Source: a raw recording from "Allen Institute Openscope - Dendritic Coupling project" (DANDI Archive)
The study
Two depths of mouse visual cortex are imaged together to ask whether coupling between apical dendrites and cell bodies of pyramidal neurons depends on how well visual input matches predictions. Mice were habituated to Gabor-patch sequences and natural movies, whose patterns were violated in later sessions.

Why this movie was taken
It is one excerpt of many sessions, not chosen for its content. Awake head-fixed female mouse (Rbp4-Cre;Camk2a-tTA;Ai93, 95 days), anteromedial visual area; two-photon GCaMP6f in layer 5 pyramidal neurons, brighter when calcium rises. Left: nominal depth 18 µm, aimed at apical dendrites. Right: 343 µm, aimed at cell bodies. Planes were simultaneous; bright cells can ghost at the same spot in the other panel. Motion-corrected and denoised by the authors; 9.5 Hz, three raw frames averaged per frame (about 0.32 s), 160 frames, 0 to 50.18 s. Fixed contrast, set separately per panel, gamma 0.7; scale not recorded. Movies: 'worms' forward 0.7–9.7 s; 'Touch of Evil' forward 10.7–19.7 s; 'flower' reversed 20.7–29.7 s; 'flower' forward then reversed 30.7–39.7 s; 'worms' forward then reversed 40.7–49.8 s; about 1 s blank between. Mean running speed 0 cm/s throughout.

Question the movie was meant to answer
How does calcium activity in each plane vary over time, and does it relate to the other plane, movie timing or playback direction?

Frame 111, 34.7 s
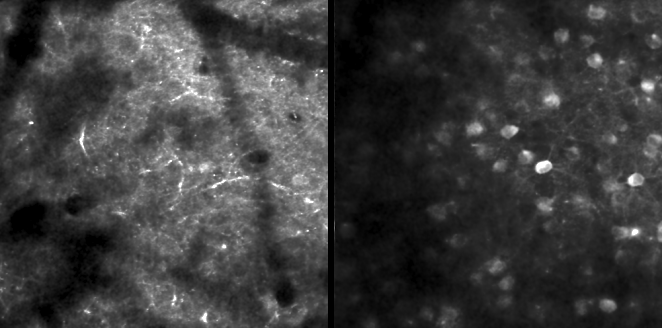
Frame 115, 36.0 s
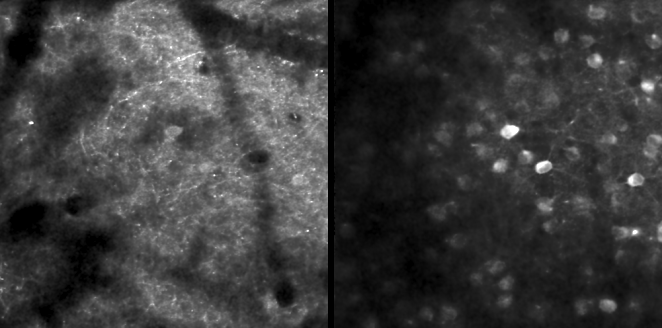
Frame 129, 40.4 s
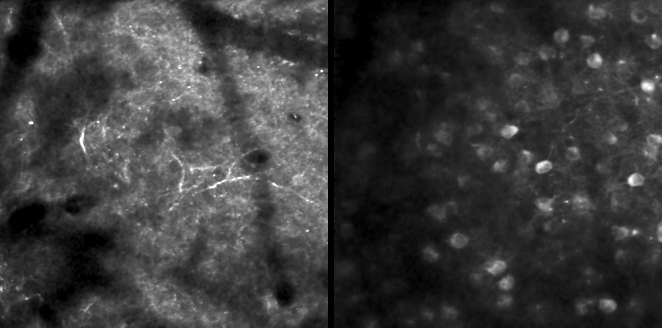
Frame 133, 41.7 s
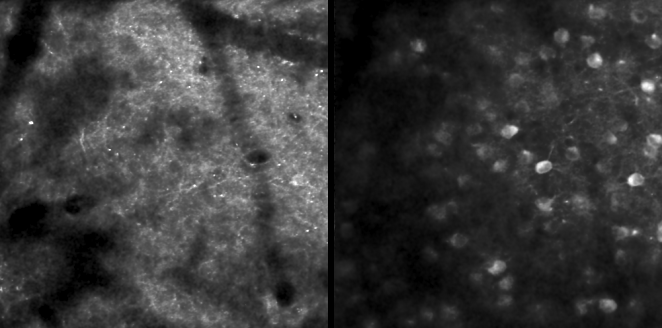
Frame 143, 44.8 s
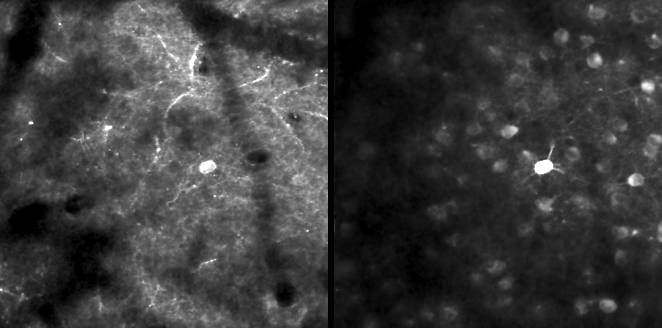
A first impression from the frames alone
The same tuft branches light with and without a burst in their leading candidate soma. Frames: the arc and distant curved branch light strongly at 34.7, 40.4-40.7 and 47.7 s. The large lower soma saturates on the second and third occasions, but at 34.7 s it shows no comparable jump; a hazy soma and a field-edge soma are bright instead. Inference: the 34.7 s event may be a dendritic spike with little somatic output, or the arc's parent is a cell not yet considered, or two overlapping branches follow nearly the same path. Established knowledge: in V1 layer 5 neurons, tuft events without somatic partners are reported to be rare [PMC6974354], so a real isolated tuft event would be unusual. The notes rest their arc pairing on two matches and do not weigh this mismatch.

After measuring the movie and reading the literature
Dendrite flash does have a weak soma partner
Superficial branches flashed three times, and in 3 of 3 flashes the same deep cell body brightened too; the first time it did so weakly enough to be missed by eye, so this is not a dendritic event without its candidate soma.

Three things the claim needs could not be tested: tracing the branches to a soma, the spikes behind each event, and the rest of the session. No repeat was found in the 5 other movies.

The first reader saw tuft branches flash three times while the likely parent soma seemed quiet the first time. The branches behave as described at frames 111, 130 and 152, at the same places to a fraction of a pixel in the median.

The quiet soma is not real. At frames 111-112 the lower soma rises from about 0.15 to about 1.0 dF/F0, with a cell outline, in the tuft's onset frame, and too strongly for left-to-right crosstalk. So the soma responds in 3 of 3 events. It was missed because the later two saturate the display. The reader's own refuting condition is met.

The pairing is likely, not proven. This soma has the largest jump common to all three events, three times the next site. Random triplets match that never in the whole movie, in 0.5% of late-movie draws and in 2.1% of draws from the 50 most active frames. The last is the fair test, because these events fall in active periods. Against the pairing, the horizontal link branch barely joins the first event, event images correlate only 0.61-0.66, and parallel branches exist.

What survives is quantitative. The soma's first event is 0.15 of the later ones in unsaturated pixels. The tuft's is 0.36-0.70 with masks that partly favour frame 111, and 0.39-0.42 with an arc mask that does not. The same soma had a small event at frame 8 with no tuft signal. A brief fast burst, or a tuft-led event with few spikes, would fit; both are inference, and 0.32 s frames cannot separate them.

Processing matters. Fixed contrast and saturation created the impression of a silent soma. Three-frame averaging blurs order, and the authors' denoising could alter amplitudes or share signal across frames; neither readily makes a cell-shaped rise in one soma, but their effect on the ratio is untested. The excerpt was not chosen for this event, yet holds only three. There is no z-projection, but the shallow plane shows only part of any tuft.

Francioni et al. (PMC6974354) already report nearly obligatory somatic partners for tuft events, soma events lost before the tuft, a spike-frequency threshold for tuft calcium, and weak GCaMP6f sensitivity at the soma. The record reports no such event. Left as new is at most one untraced example in AM; its main use is as a caution about saturated displays.

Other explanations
1. Different parent, one outside the field or plane, or another branch on nearly the same path at 34.7 s. For: the horizontal link near (205,167) reaches only 0.12 at 111, already 0.11 at 109, against 0.26 and 0.32 later; image correlation between events is only 0.61-0.66; parallel branches visible at 152-153; third-branch overlap is looser. Against: sub-pixel median overlap on three branches and the soma's coincident rise. About 0.15.
2. Tuft-initiated event with weak somatic output in this cell. For: the ratio shift, and the frame-8 soma event (onset jump 0.067 against 0.096 at 111) with no tuft signal (core -0.007; frames 1-99 give -0.009 +/- 0.010), so soma size alone does not predict tuft signal. Against: a short fast burst predicts the same; 0.32 s frames cannot order initiation. About 0.10.
3. Display or processing artefact for the ratio shift. Saturation explains why the weak rise was missed, but the shift survives in unsaturated pixels. Denoising effects could not be tested. About 0.05.

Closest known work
PMC6974354 (opened in passages), Francioni et al. 2019, V1 layer 5 in awake mice, is nearest. Same: almost all tuft events have a somatic partner; around 40% of somatic events attenuate before the tuft, smaller ones more often; somatically driven spiking reaches distal dendrites reliably only above about 50 Hz; GCaMP6f is less sensitive at the soma during low-frequency spiking. This covers the weak-soma event and the frame-8 soma-only event. Differs: V1 not AM, compartments of identified neurons. Left as new: at most one untraced AM example of an event-to-event tuft/soma ratio change, which I did not find in the passages read.
PMC13537764 (opened in passages): frontal layer 5 tufts and somata; warns that hemi-trees of one cell may act independently (citing Otor et al. 2022, not opened).
PMC10192216 (opened, little returned): earlier OpenScope soma/dendrite dataset.

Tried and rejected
Crosstalk as the source of the soma rise at 111; drift; the field-edge and two hazy somata as sole parent (each misses at least one event); saturation as the whole cause of the ratio change; chance coincidence (weakest at 2.1%); a V1 branch as replication (a soma ghost). Not tested: denoising effects, full session, z-stack tracing, movie timing (three events cannot test it).

